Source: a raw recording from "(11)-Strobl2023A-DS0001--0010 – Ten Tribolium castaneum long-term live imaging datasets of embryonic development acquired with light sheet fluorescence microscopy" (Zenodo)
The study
An archive of untreated transgenic red flour beetle embryos filmed by digitally scanned light sheet microscopy from one direction during blastoderm formation. Six express mRuby2-tagged alpha-tubulin only; four, including this one, also express H2B-mEmerald.

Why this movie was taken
It is one recording of a reference collection of normal development, not chosen for a particular event. One living, dechorionated embryo of the double homozygous Gruul #8 line (line and colours inferred from the paper and the two channels). Green: histone H2B-mEmerald (chromatin). Red: alpha-tubulin-mRuby2 (microtubules and free tubulin). No treatment or stimulus. Single panel, long axis vertical; which end is anterior and which side faces the camera are unknown. 41 frames, 6 min apart, 0 to 240 min. Recording starts about 15-16 h after egg laying (mostly at 20 C), just before a synchronous nuclear division. About 1.29 µm per pixel. Each frame is a z maximum projection, so depth is lost, from an 8-bit preview that the authors intensity-adjusted, possibly per time point; brightness is not quantitative. The right side is dimmer, probably from one-sided illumination. Time stamp and scale bar are blacked out.

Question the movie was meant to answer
How do chromatin and microtubules at the embryo's surface change over these 4 h, in what order, and is timing the same across the visible surface?

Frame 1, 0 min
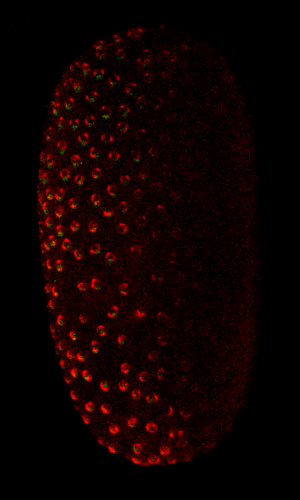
The embryo is a syncytium: its nuclei share one cytoplasm around the yolk, each with its own territory of cytoplasm and microtubules (an energid). From other work on Tribolium, nuclei multiply inside the yolk, reach the surface, divide there several more times nearly in step, and are then enclosed by membrane to form the blastoderm epithelium, which later separates into serosa and germ rudiment. H2B-mEmerald follows chromatin through condensation, segregation and decondensation. Alpha-tubulin-mRuby2 shows microtubules switching between centrosomal arrays and spindles. Together they can order these events and test whether distant nuclei keep the same time.

The energids have already reached the surface but remain sparse, with broad gaps of cytoplasm between them, so several divisions probably lie ahead. Tubulin is concentrated around each nucleus as a ring or crescent, often with two brighter caps on opposite sides, probably separated centrosomes. Chromatin lies inside in small patches rather than an even disc, and no separated daughter sets are evident. This fits late prophase or prometaphase. Near one pole tubulin fills more of the ring interiors, perhaps because those nuclei are slightly ahead, though viewing angle could contribute. The dim flank reflects illumination and cannot be read as lacking nuclei.

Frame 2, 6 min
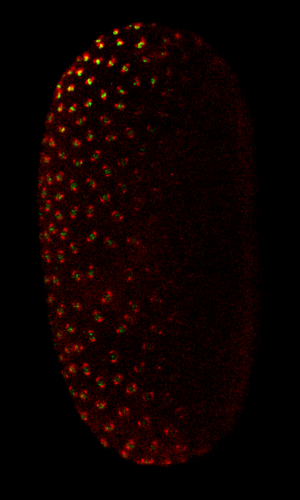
The energids are building spindles and moving further into mitosis, with one end of the embryo leading. Across most of the visible surface the tubulin rings and crescents have resolved into two caps on opposite sides of each nucleus, with patchy chromatin between them. This fits separated centrosomes gathering microtubules into spindle poles during prometaphase.

At the leading pole, chromatin is brighter and compact, and tubulin lies tight against it, as expected near metaphase. Toward the opposite pole the caps stay farther apart and the chromatin looser. The graded change suggests a mitotic wave, probably from a cell-cycle signal spreading through the shared cytoplasm; in Drosophila syncytia, Cdk1 activity spreads this way. Uneven imaging could exaggerate the brightness difference, but not easily the change in shape.

The energids have also been carried together toward the leading pole, by about 25 µm in the leading half, 15 µm in mid-embryo and 5-10 µm near the trailing end. Neighbours kept their arrangement, so cortical cytoplasm or yolk probably carried them.

I earlier suggested that nuclei with filled rings were ahead; that pole is now the laggard, so the filling did not mark advance. Clearly separated daughter sets are not yet evident.

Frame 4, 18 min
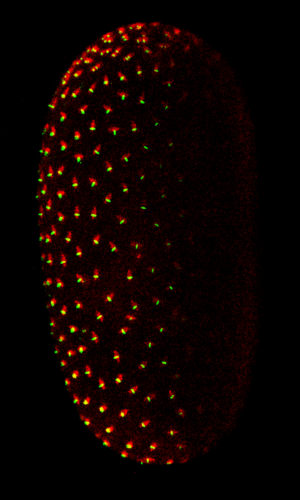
Most energids have assembled metaphase spindles, while those at the leading pole are entering anaphase. By 12 min chromatin had compacted between opposed tubulin caps across the surface. Most nuclei now hold a narrow plate, some clearly crosswise to the spindle. Paired chromatin spots near the leading pole fit separating sister sets, probably because APC/C activation there has triggered cohesin cleavage first. This strengthens the case for a mitotic wave; the lag across the embryo is probably only minutes.

The energids are still being carried back and forth. After drifting about 5-12 µm away from the leading pole by 12 min, those in the leading half have since travelled about 15 µm toward it, crowding there, while mid-embryo moved about 5 µm and the opposite end barely shifted. Graded transport suggests flow of cortical cytoplasm or yolk, probably driven by cell-cycle-linked actomyosin contraction.

Chromatin now trails tubulin along this direction, with less offset at the quieter end; motion between sequential channel exposures probably explains this better than one-sided spindles.

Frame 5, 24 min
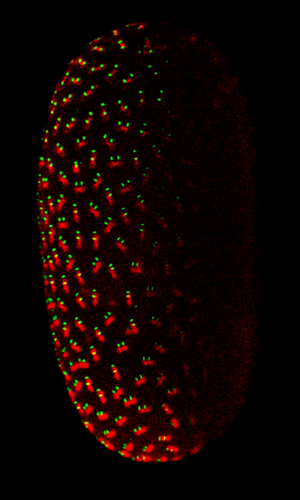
Nearly all visible energids have now passed into anaphase, so APC/C has probably been activated across the whole visible surface within minutes. Plates that were single at the trailing end six minutes ago are now paired sister sets lying across spindles drawn out into bars or dumb-bells. The sets are farthest apart near the leading pole and still close together at the opposite end, so the wave's small lag persists. Many pairs separate along the embryo's surface, in varied directions, which should leave both daughters at the surface.

The cortical flow has reversed. Neighbouring spindles keep their arrangement but have moved back from the leading pole, by about 5-6% of embryo length in the middle and much less near the trailing pole. This argues for bulk transport rather than individual migration, probably as cortical contraction relaxes or shifts. Chromatin's offset has flipped with it and again trails tubulin, which strengthens the sequential-exposure explanation: the spindles are not truly one-sided.

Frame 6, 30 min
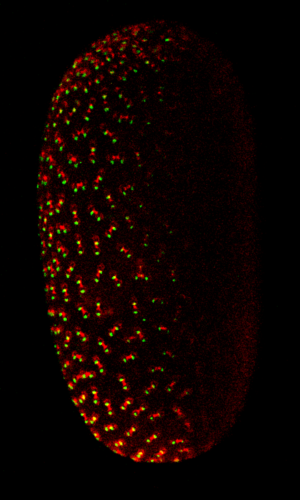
The energids are finishing chromosome separation: most visible spindles are in late anaphase or telophase. Compact sister chromatin sets sit at opposite ends of a narrow tubulin bar, probably the central spindle whose antiparallel microtubules help push them apart. Faint tubulin loops at the bar ends are probably astral microtubules around the daughters, preparing to claim separate territories. Membrane is unlabelled, so incomplete cytokinesis cannot be judged here.

The lag persists. Near the leading pole many bars have given way to small, separate tubulin foci, as expected when Cdk1 activity falls and spindles disassemble, while thick bars and closer sisters remain at the trailing end.

Transport now diverges: energids in the leading third moved about 5-10 µm toward their pole, those in the trailing half about 10-20 µm toward theirs and partly toward the dim flank, and those between barely shifted. The trailing end is therefore not consistently quiet. Chromatin's offset has flipped again, most strongly through the leading half and mid-embryo, so the surface there was probably already flowing toward the leading pole during this exposure. Returning flow and newly doubled nuclei probably both contribute to crowding there.

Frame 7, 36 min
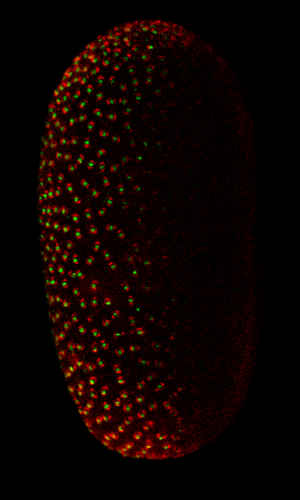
The energids have finished mitosis, and each sister chromatin set now organises its own territory. Across the visible surface, including the lagging end, the central-spindle bars have gone and about twice as many separate tubulin crescents and rings surround single chromatin patches. Many patches look broader and softer than the compact dots of six minutes ago, fitting decondensation and nuclear reassembly as Cdk1 activity falls. Daughters are spacing out, probably pushed apart by their astral microtubules, although some sister pairs remain recognisable.

Many nuclei already have tubulin on two opposite sides. This probably marks duplicated centrosomes separating for the next cycle, as in Drosophila, though a cap facing the sister could be a spindle-midzone remnant.

The exit lag is now hard to see, so it is probably shorter than the sampling interval. Cortical transport has reversed and strengthened: energids were carried toward the leading pole by about 5% of embryo length (25-30 µm) in mid-embryo and 2-3% in the trailing half. Chromatin is better centred within tubulin, so this surge was probably nearly over during this exposure.

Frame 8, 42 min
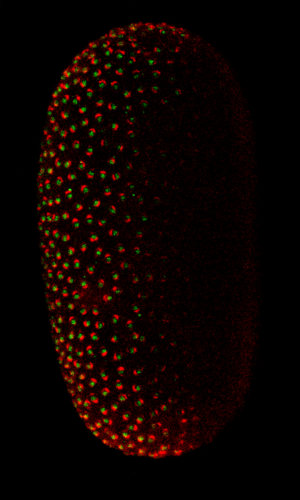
The energids have entered interphase almost together, with no lag now evident between the two ends. Chromatin patches are broader, rounder and softer than at 36 min, which fits decondensation inside rebuilt nuclei.

Most nuclei now carry one strong tubulin cap or crescent on a single side. Its direction varies between neighbours, so motion between channel exposures cannot explain it. The cap is probably the array around a centrosome, or around a duplicated pair not yet clearly separated. In some likely sister pairs the caps face away from each other, as expected if each daughter kept its centrosome at the former spindle pole. I earlier favoured separating centrosomes for the two-sided tubulin at 36 min; a polar array plus spindle remnant now fits better in many nuclei.

Nuclei have spread more evenly and most sister pairs are lost, probably because neighbouring asters push or pull territories apart. Recognisable groups in mid-embryo moved about 1-2% of embryo length toward the trailing pole, and crowding at the leading pole eased, so cortical transport continues.

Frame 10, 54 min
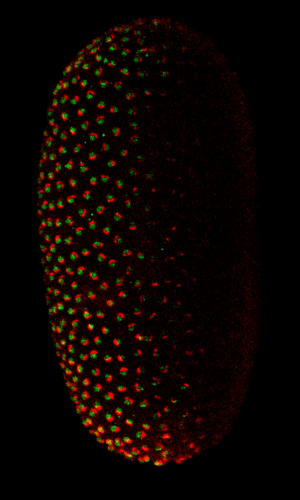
The energids are staying in interphase and no division has begun, so this pause has lasted at least 12 min. Chromatin patches have become somewhat larger and lumpy while staying soft-edged, which fits nuclei swelling as they import protein and unpack, probably while replicating DNA. Neither end is clearly ahead.

Most nuclei keep a tubulin cap on one side, and it still faces different ways in neighbours. In many it has spread into a broad crescent, sometimes with two lobes, around part of the nucleus. This may mark a duplicated centrosome pair beginning to part, though neither centrosomes nor DNA synthesis is labelled.

Spacing stays fairly even, so asters probably still hold territories apart. Energids from mid-embryo to the trailing end drifted together by only about 5-7 µm toward the trailing pole and slightly toward the dim flank, while the leading end hardly moved, so flow is much weaker than around mitosis. The embryo's outline also lengthened by about 2-3%, possibly as cortical contraction relaxes after mitosis and the poles refill.

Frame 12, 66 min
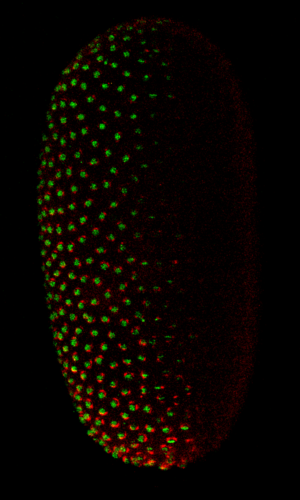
The energids are reorganising their microtubules late in interphase, probably approaching prophase, but none has visibly divided. At 60 min the broad one-sided tubulin caps were still common. By 66 min many have shrunk to thin arcs or small spots, often on two separated sides of the nucleus. This favours duplicated centrosomes moving apart around the nuclear envelope, strengthening the idea raised by the two-lobed crescents. Chromatin fills each nucleus with coarser clumps, as expected in early condensation, but no metaphase plates span the field. Preview scaling could brighten chromatin and dim tubulin, so the change of shape is the better evidence.

Timing may be diverging again: tubulin has thinned most in one half, while stronger crescents persist toward the opposite pole. Uneven imaging could contribute, so I would not yet call this a new wave.

Energids through much of the embryo drifted together about 8-10 µm toward the pole with stronger crescents, including a small shift toward the dim flank, while the far end moved less. Slow bulk cortical flow therefore probably continues between divisions.

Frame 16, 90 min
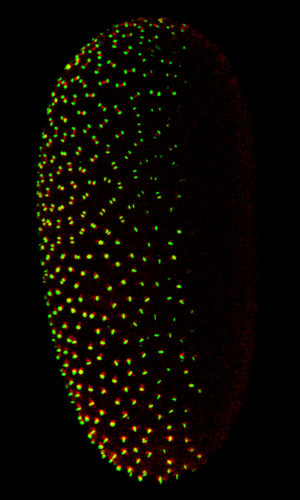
The energids have begun another division, confirming the timing difference I hesitated over at 66 min as a mitotic wave. It starts at the end where tubulin thinned first. Chromatin there was compact by 72 min, while mid-embryo nuclei were still lumpy. By 78 min chromatin was compact over most of the surface, with tubulin gathering against it, though nuclei at the trailing end were still loose and lumpy. By 84 min most nuclei held metaphase plates while the leading pole entered anaphase.

Sister sets are now separating as far as mid-embryo, and near the leading pole they are linked by central-spindle bars. The other half remains in metaphase. The anaphase front therefore crossed roughly 40% of the embryo in six minutes, more slowly than in the previous division, which reached nearly the whole surface in that time. APC/C activation probably now spreads more slowly or from more graded starting times.

Anaphase follows the last by about 66-72 min. Nuclei shifted only about 5-10 µm toward the leading pole, but the trailing tip bulged outward by nearly 3% of embryo length (about 17 µm) before anaphase, probably as cortical tension there relaxed or yolk flowed in.

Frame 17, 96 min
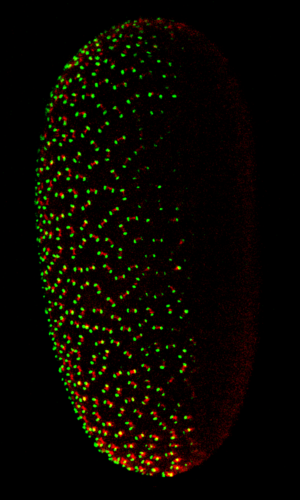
The second division has now swept the whole visible surface. The energids that were still in metaphase in the trailing half have split their chromosomes within six minutes, leaving paired sister sets joined by tubulin bars, probably central spindles. APC/C activation has therefore probably reached every visible nucleus, about 12 min or less after anaphase began at the leading pole. Exit remains graded: near that pole many bars have shrunk to small foci and sister pairs are harder to recognise, fitting telophase, while spindles at the trailing end are thicker and their sisters closer together.

Transport has reversed as well. Recognisable groups from mid-embryo into the trailing half moved about 2–3% of embryo length toward the trailing pole, while the leading end barely shifted. Energids crowd at the trailing tip, which has itself drawn back slightly, probably through actomyosin contraction around mitotic exit. The same direction of flow accompanied anaphase in the first division, so it probably belongs to this stage of the cycle.

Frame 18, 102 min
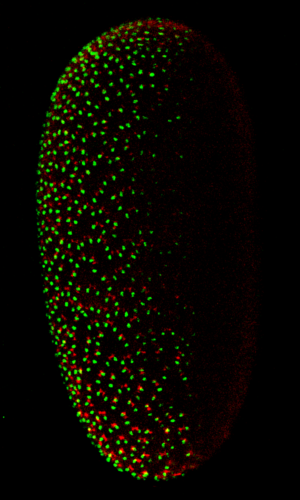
The energids are leaving their second division in this recording, and the exit still follows the wave. Toward the leading pole, chromatin has rounded into single, evenly spaced patches, most sister pairs can no longer be recognised, and only faint tubulin foci remain. This fits spindle breakdown and nuclear reassembly after Cdk1 activity falls. Toward the trailing pole, sister sets have moved farther apart but many still flank short, thick tubulin bars, probably compacting central-spindle remnants, so these energids are in telophase. After the previous division, such bars disappeared almost everywhere at once; the wider spread here is expected from the slower anaphase front.

Cortical transport has reversed again, and strongly. Energids in mid-embryo were carried about 30-35 µm (6% of embryo length) toward the leading pole, falling to 2-3% near the trailing end, while the retracted trailing tip has pushed back out and its crowding has eased. This repeats the surge at the end of the first division, so flow is probably tied to mitotic exit, perhaps through cortical contraction. Tubulin now lies clearly toward the leading pole from the chromatin, again matching exposure delay during movement.

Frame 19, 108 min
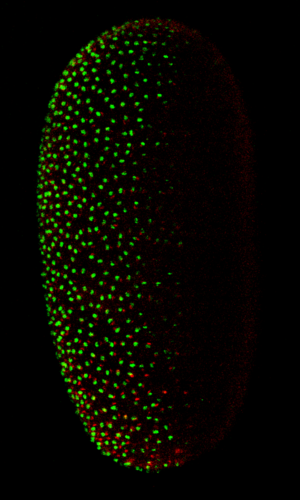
The energids have now left mitosis across the whole visible surface, and the trailing half has caught up. The thick tubulin bars there at 102 min have gone, and most nuclei keep only a compact tubulin spot beside one rounded chromatin patch. This fits central-spindle disassembly and nuclear reassembly, with microtubules probably regrouping around each daughter's centrosome, though some spots could be midzone remnants. The spots remain stronger toward the trailing pole and only faint elsewhere, so a small exit lag probably persists.

Most sister pairs can no longer be recognised and spacing is more even, as after the previous division, probably because new asters separate the territories.

The cortex is converging on mid-embryo. The trailing half kept moving toward the leading pole, by about 15-25 µm, while the leading half turned back by about 5-10 µm. The trailing tip, which had pushed out at 102 min, drew back by nearly 2% of embryo length and the leading tip stayed put, so cortical contraction probably still pulses there after mitosis. Many tubulin spots in the trailing half lie toward the dim flank; this shared direction suggests exposure offset during movement as well as one-sided centrosomal arrays.

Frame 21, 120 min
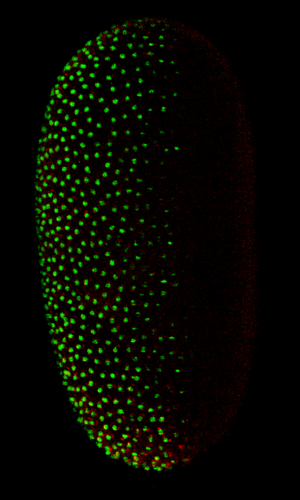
The energids have settled into interphase after their second division, and the last exit lag has nearly gone. Chromatin patches have become broader, lumpier and softer-edged, as expected of rebuilt nuclei swelling and probably copying DNA. The compact tubulin spots in the trailing half weakened by 114 min and are now mostly small foci or thin arcs on varied sides of the nuclei. This probably reflects loss of spindle remnants and growth of centrosomal arrays. Tubulin stays strongest at the trailing tip, perhaps because that end is still slightly behind. The broad crescents of the previous interphase have not returned, perhaps because territories are now smaller, though preview scaling could hide weak arrays.

The cortex swung back once more before quietening. By 114 min nuclei had been carried toward the trailing pole by about 13-18 µm in the leading half and mid-embryo and 5-10 µm farther back, with a smaller shift toward the dim flank. They then held nearly still and the trailing tip stayed put, suggesting that contraction after mitosis has subsided. Spacing has become more even, probably maintained by asters.

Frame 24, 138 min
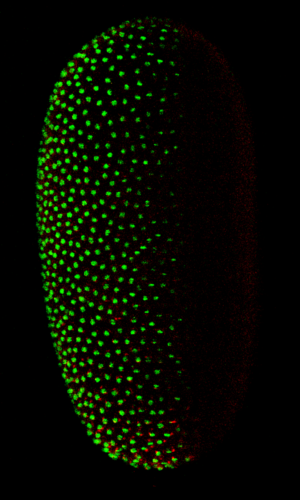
The energids are still in interphase, with no metaphase plates or paired sister sets, so the pause since mitotic exit has lasted about 30 min. Chromatin patches have become slightly fuller and brighter and many stay lumpy, which fits nuclei growing and probably replicating or finishing replication; brightness itself could come from preview scaling. Neither half is clearly condensing first.

Tubulin remains in small foci and short arcs beside the nuclei, on varied sides. A few nuclei in the trailing half seem to have foci on two sides, possibly duplicated centrosomes parting, but these could belong to neighbours. The signal stays strongest at the trailing tip long after exit, which weakens my idea that this end is still lagging; local microtubule density or imaging is as likely.

Cortical transport has resumed gently. From 126 min, nuclei in the trailing half kept their arrangement while moving about 10 µm toward the leading pole, probably carried by bulk flow, while the trailing tip barely moved.

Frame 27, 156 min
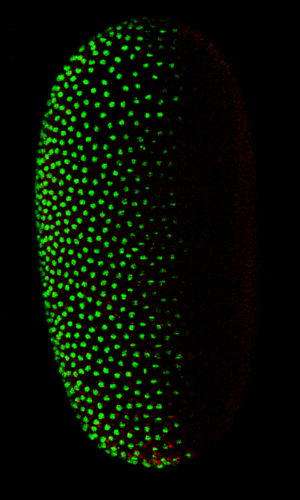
The energids are still in interphase, and their cell cycle is clearly getting longer. At the leading pole about 72 min have passed since anaphase began, longer than the whole previous cycle of roughly 66 min, yet no compact prophase nuclei, metaphase plates or sister sets are visible anywhere. In Drosophila, late syncytial cycles lengthen as the nuclear-to-cytoplasmic ratio rises and checkpoint kinase Chk1 holds Cdk1 back while DNA replicates more slowly; a similar brake is probable here.

Chromatin patches have grown slightly broader, many with notched or lobed outlines, which fits nuclei continuing to swell in interphase; preview scaling may exaggerate the growth but not easily the lobes. Tubulin remains in small foci and thin arcs, fainter across much of the trailing half and strongest at its tip, with no spindle poles assembling.

The trailing half kept drifting as a sheet, another 5–8 µm toward the leading pole, fastest in the first six minutes and then slowing, so the cortical flow is probably subsiding.

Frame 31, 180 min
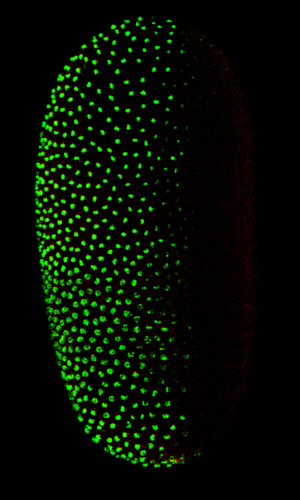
The energids are entering their third division of this recording, and the wave again starts at the leading pole. Chromatin stayed lobed until about 168 min. By 174 min many nuclei in the leading half looked hollow, as if chromosomes were condensing against the nuclear envelope in prophase. Now chromatin there has compacted into small dots and short bars with faint tubulin against them, fitting prometaphase or early metaphase, while the hollow stage has moved into the trailing half. This sequence probably follows Cdk1 activation travelling through the shared cytoplasm. Nuclei near the trailing tip are also more compact than the hollow band about 65-80% of the way along the embryo, a difference absent six minutes earlier, so curvature alone is unlikely and a second, weaker start there is plausible; Drosophila mitotic waves can run in from both poles (PMC3813724).

No sister sets are visible, so the leading pole has gone about 96 min without a new anaphase, compared with roughly 66–72 min last time. The cycle has therefore lengthened clearly, as the probable checkpoint brake predicts.

Mid-embryo nuclei shifted little until 174 min, then some moved about 5–10 µm toward the trailing pole, suggesting that cortical flow is resuming with mitotic entry.

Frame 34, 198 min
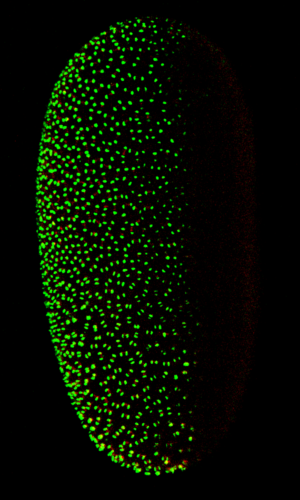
The energids have carried out their third division of this recording, again as a wave from the leading pole. By 186 min the hollow prophase nuclei had compacted everywhere; by 192 min sister sets were separating through roughly the leading half while the trailing half held narrow metaphase plates. Six minutes later nearly all those plates have split into close, surface-parallel pairs, while leading-half sisters have spread so far that many pairs are hard to match, as expected in telophase. APC/C activation therefore probably crossed the embryo at about the previous wave's pace, although the gap since the last anaphase has grown to about 102–108 min. The brake seems to lengthen mainly interphase, leaving mitosis quick.

The early compact nuclei near the trailing tip did not reach anaphase before their neighbours in any visible frame, and a few there still look single. A second start may therefore have advanced chromosome condensation without bringing anaphase forward.

The trailing tip has pushed out steadily by about 2% of embryo length, probably as cortical tension or yolk flow shifts during mitosis.

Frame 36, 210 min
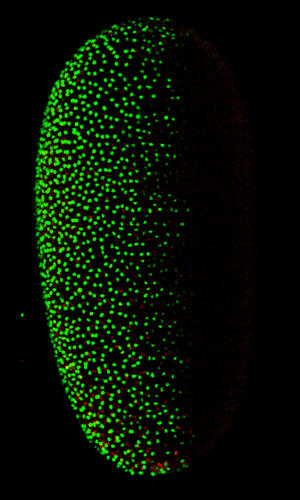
The energids are leaving their third mitosis in this recording, again from the leading pole onward. By 204 min chromatin near that pole had rounded into single patches with little tubulin beside them, while sister sets in the trailing half had moved apart around short, thick tubulin bars, fitting telophase central spindles. Those bars have now mostly shrunk or broken into spots and short curved strands between the nuclei. Chromatin has rounded throughout and few sister pairs remain recognisable, as expected when Cdk1 activity falls and nuclei rebuild. The surviving strands are probably midzone remnants mixed with new centrosomal arrays; being commonest in the trailing half, they suggest that a small exit lag persists.

The nuclei are visibly more crowded but fairly evenly spaced, so asters probably still partition the shrinking territories. Cortical transport has surged again: mid-embryo nuclei moved about 20 µm (3-4% of embryo length) toward the leading pole, mostly after 204 min, the trailing part about 10-15 µm, and the leading tip hardly at all. The same flow followed both earlier divisions but was stronger, so it is probably a recurring contraction at mitotic exit that weakens. The trailing tip bulged by under 1% of embryo length and returned.

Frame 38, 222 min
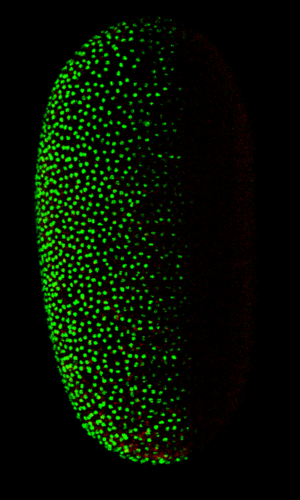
The energids have settled into interphase after their third division. Chromatin patches have become somewhat fuller and softer-edged, as expected of rebuilt nuclei swelling, and no sister sets or plates are visible. The curved tubulin strands in the trailing half have mostly dwindled to faint foci by 222 min, so midzone remnants have probably been dismantled and the last exit lag has nearly gone. Tubulin persists as a diffuse mesh at the trailing tip, as it did throughout the previous interphase.

The cortex is still moving noticeably. The trailing tip drew back steadily by about 2.5% of embryo length while the leading tip held still. Mid-embryo nuclei, keeping their arrangement, returned about 2–2.5% of embryo length toward the trailing pole and roughly half as far toward the dim flank. The trailing quarter first moved a few micrometres with the retracting tip, so the two flows converged, and by 222 min all regions were moving toward the trailing pole. A similar return and tip retraction followed the second division, which supports a contraction pulse after mitosis, probably actomyosin-driven; yolk flow could contribute.

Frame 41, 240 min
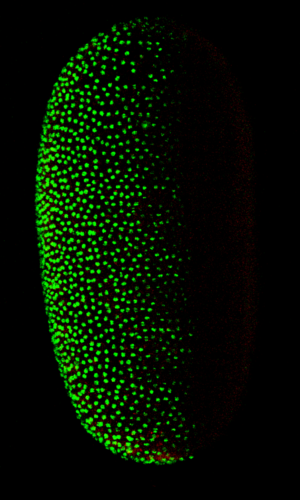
The energids are spending the end of the recording in interphase, with no condensed prophase nuclei, plates or sister sets in either half. Chromatin patches have become slightly fuller and many now look notched or lobed, as they did midway through the previous interphase. This fits nuclei swelling and probably replicating DNA. Tubulin remains in faint foci and short strands, strongest as a mesh at the trailing tip. The leading pole is only about 48 min past anaphase, so with the last gap at 102-108 min, no fourth division is due yet.

The trailing tip has stopped drawing back, so the contraction has probably subsided. Nuclear spacing has become more regular, probably through balancing asters.

Over four hours the energids completed three divisions, each led by the same pole, with interphase lengthening while mitosis stayed quick. Without a membrane marker, cellularisation cannot be judged, and no clear difference between serosa and germ rudiment nuclei has emerged.

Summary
The embryo is a syncytium whose nuclei divide at the surface of a shared cytoplasm, each organising its own microtubules. At 0 min sparse nuclei sat inside tubulin rings or crescents, preparing to divide. The first division reached anaphase at the leading pole by 18 min and almost everywhere by 24 min. By 36 min tubulin crescents surrounded separate daughters. A second anaphase began at the same pole by 84 min and had swept the visible surface by 96 min. A third began by 192 min and had spread almost everywhere by 198 min. Each time, chromatin condensed, sister sets separated along spindles, and rebuilt nuclei spread apart, probably spaced by asters. After each anaphase the cortex surged toward the leading pole and swung back, by up to about 35 µm in six minutes after the first two divisions and about 15 µm after the third; interphase flow was much slower. Time between successive anaphases lengthened from about 66–72 to 102–108 min, while mitosis stayed quick. At 240 min the nuclei were crowded, regularly spaced and in interphase; no membrane marker shows whether cellularisation had begun.

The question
The movie answers this clearly for order and partly for timing. Chromatin compacts as tubulin caps become spindles, aligns into plates, splits as central-spindle bars form (24–30, 90–96, 192–198 min), then decondenses as the bars give way to foci or crescents (36–42, 102–108, 204–210 min). Timing is not the same across the surface. One pole leads anaphase in all three divisions, by about 6–12 min; at 90 min it had separated sisters while the other half held metaphase plates, and at 96 min thick bars remained only toward the trailing pole. In the third division chromatin also condensed early near the trailing tip, without an early anaphase there. The lag fades in interphase. Interphase tubulin arrays looked weaker after the second division, but display scaling or bleaching could explain this. Six-minute sampling limits wave speed, and the dim flank and the unseen side cannot be assessed.

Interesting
1. One pole led every anaphase, and the second and third waves looked slower than the first; Drosophila waves also slow from cycle to cycle (PMC3813724). Cdk1 or APC/C activation may spread from a persistent early region. In two sister embryos of this collection the second and third anaphases began at one end in one and in mid-embryo in the other, so the starting place is not fixed. Leadership here is near certain, slowing moderately so, mechanism speculative. Image a Cdk1 sensor every 30 s with a regional marker to identify the pole, and locally warm or cool either end.

2. Interphase lengthened while mitosis stayed brief. Rising nuclear-to-cytoplasmic ratio acting through Chk1 could explain this. Two sister embryos lengthened similarly, from about 66–72 to 102–120 min, so this is probably normal development; light exposure or temperature shared by all recordings could contribute. Compare less-exposed embryos at controlled temperature, deplete Chk1 by RNAi, and follow replication with PCNA.

3. Neighbouring nuclei moved together and repeatedly reversed. The largest movements came around mitosis, mostly from metaphase to early interphase, and the trailing tip bulged before or during mitosis and retracted afterwards. Drosophila nuclei also move collectively along the long axis after metaphase and anaphase onset (PMC3813724). Pulsed actomyosin contraction or yolk flow could mix or position nuclei. Confident of the transport and its timing, less of its cause; sister embryos also showed flow around division, but of varying size. Image myosin and yolk, then inhibit Rho kinase.

